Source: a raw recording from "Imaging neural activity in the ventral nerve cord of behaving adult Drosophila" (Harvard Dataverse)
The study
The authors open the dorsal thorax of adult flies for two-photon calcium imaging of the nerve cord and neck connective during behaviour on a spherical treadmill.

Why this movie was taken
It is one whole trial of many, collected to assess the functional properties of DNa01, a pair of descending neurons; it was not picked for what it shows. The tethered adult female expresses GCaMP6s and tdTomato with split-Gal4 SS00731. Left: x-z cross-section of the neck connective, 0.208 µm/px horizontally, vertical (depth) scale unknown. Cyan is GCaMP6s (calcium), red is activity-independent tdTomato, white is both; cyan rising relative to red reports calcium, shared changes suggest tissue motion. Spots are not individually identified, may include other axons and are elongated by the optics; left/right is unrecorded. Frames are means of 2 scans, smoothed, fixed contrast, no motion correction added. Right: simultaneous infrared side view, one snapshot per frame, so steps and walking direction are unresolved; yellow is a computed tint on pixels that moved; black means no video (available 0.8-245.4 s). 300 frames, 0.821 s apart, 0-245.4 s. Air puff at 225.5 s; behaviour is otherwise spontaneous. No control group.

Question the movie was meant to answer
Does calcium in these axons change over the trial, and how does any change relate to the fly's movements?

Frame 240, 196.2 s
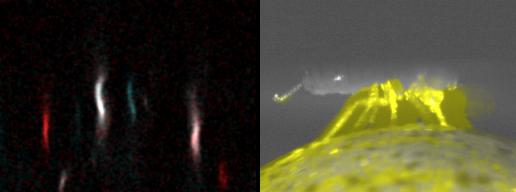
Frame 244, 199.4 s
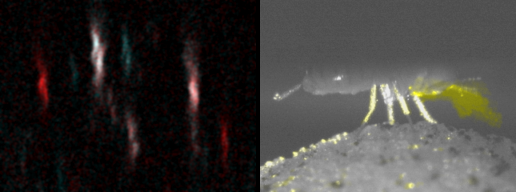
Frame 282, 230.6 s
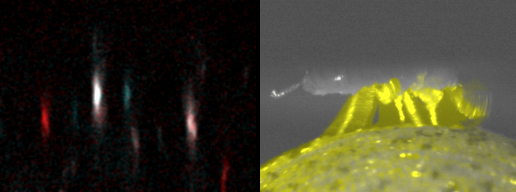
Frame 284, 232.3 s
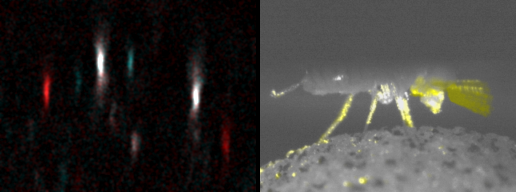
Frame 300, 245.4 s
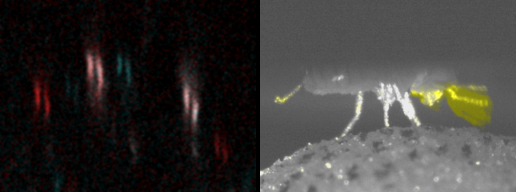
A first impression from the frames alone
After the puff the fly moves vigorously for about 4 s with only the left axon raised; the right stays near rest. Seen: after more than 20 s of rest both axons are tdTomato-dominated. The left gains GCaMP6s within about a second of the puff, while the right, including both displaced copies, stays near rest until about 230 s and rises by 231.4 s. Established: sensor kinetics should be alike on both sides. Inference: descending drive returned one-sidedly, as a turn or a lateralised sensory response would require, so vigorous movement does not need both axons raised. There was only one puff, its side is unrecorded and turning was not measured.

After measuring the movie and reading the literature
One steering axon rises before its partner
After one air puff to one resting fly, calcium rose at once in one of two paired axons while the other stayed near rest for about four seconds of interrupted movement, and similar one-sided starts occurred in about half of the movement starts counted, mostly without a puff.

What could not be tested comes first: whether the fly turned, and from which side the puff came. Ball matching between snapshots failed for most moving frames and cannot separate yaw from forward walking.

What is seen: after about 20 s of near-stillness, one air puff at 225.5 s set this fly moving. The GCaMP6s/tdTomato ratio of the image-left axon climbed from 0.285 to 0.56 at 226.5 s and 0.88 by 229.8 s, 10 to 21 resting standard deviations. The image-right axon stayed at 0.28-0.38, within 2 standard deviations, then jumped to 0.67 at 230.6 s and equalled the left by 232.3 s. Red fluorescence of the right axon persisted, both its motion-displaced copies stayed low, nothing saturated in the asymmetric frames, and a second segmentation agreed. Two-scan averaging and smoothing may shift timing by about a frame but cannot make this. The observation is real, in 1 of 1 puffs in this movie.

Several measurements soften it. The ball almost stopped at 228.2 s. The left was drifting up and the right down before the puff. The right was marginally raised in places. And the puff onset is ordinary: of 18 movement onsets in four movies (three flies), 9 were one-sided, 4 left-led and 5 right-led, and the puff onset's asymmetry ranks 9th. The other 9 were not one-sided by this criterion, and a few one-sided ones include an axon still decaying from an earlier bout. One-sided frames make up 7% of moving frames here and 3%, 7% and 32% in the other movies. In the one other movie with puffs, walking resumed shortly afterwards with only the image-right axon rising, but from a raised baseline. No puff rule can be drawn.

The source paper, the nearest known work, already explains this. Left and right A1 (DNa01) axons are only moderately correlated, one-sided events accompany turning to that side, and its event detection discards near-simultaneous events. Later work ties the right-left difference in DNa01 to rotational velocity. An asymmetric steering command at the start of puff-triggered walking is the best account (about 80%); the turn and the cause of the asymmetry are inferred.

That movement can occur with only one axon visibly raised is supported, as correlation, in these three flies. GCaMP6s may miss weak firing, and necessity is untested. What remains new is one puff-aligned example. The decisive test would align all dataset puffs with the archived ball yaw.

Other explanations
1. Lateralised sensory response to the puff itself. For: the left rises within about 1 s. Against: the puff onset ranks 9th of 18 onsets in asymmetry; left drifted up before the puff. It could contribute; about 12% as the main cause.
2. Motion, focus, saturation or display artefact. For: tissue moves and axons split. Against: stable tdTomato, both copies agree, two masks agree, no saturation in frames 277-281, right reaches 0.9 seconds later. About 2%.
3. Detection limit: the right axon is weakly active below what GCaMP6s shows, or is slower. For: right marginally raised (up to 1.9 SD). Against slowness: right leads in 5 of the 9 one-sided onsets, one of them (165.0 s) in this fly. Weak firing cannot be excluded. About 3% as a full account.
4. The right spot is not the DNa01 partner. For: spots are not identified. Against: bright, roughly mirror-placed, r=0.76 with the left over the trial. About 3%.
Decay caveat: some one-sided onsets (for example 165.0 and 96.0 s) include an axon still decaying from the previous bout; the puff onset, after 20 s of rest, is cleaner.

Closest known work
Nearest: PMC6197219 (opened; source, same dataset): same neurons, sensor and plane; reports one-sided A1 events with ipsilateral turning. What is left as new is only one example after a puff, with no puff-aligned comparison found.
PMC12279373 (opened, passages): paired DNa01 recordings show rotational velocity follows the right-left difference; DNa02 (not DNa01) is shown to respond to lateralised sensory stimuli with contralateral inhibition. Differs: electrophysiology, not an air puff after rest.
PMC12778575 (opened, passages): DNa01 right-left calcium difference correlates with rotational velocity in 10 flies. Differs: no puff-onset analysis in the passages read.
PMC9605690 (opened, passages): many walk-encoding descending neurons encode turning; other cells (DNx01) respond to puffs. Differs: not DNa01.
PMC3828193 (abstract only): crickets orient walking by air-puff angle. Differs: species, no DNa01.

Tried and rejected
Focus loss, tissue splitting, saturation and mask choice as causes: rejected. Averaging: each frame is a mean of 2 scans and is smoothed; this can blur timing by about one frame but cannot hold one axon low for five frames while its neighbour rises. Excerpting: the whole trial and three whole movies were measured. Fixed left-first order or an intrinsically slow right axon: rejected. Puff-specific asymmetry: not supported (rank 9 of 18). Turn direction from ball texture: attempted and failed; the same matcher gave correlation 0.99-1.00 and zero shift at rest. Positive control: the same ratio finds both axons high in 163 of 213 moving frames.

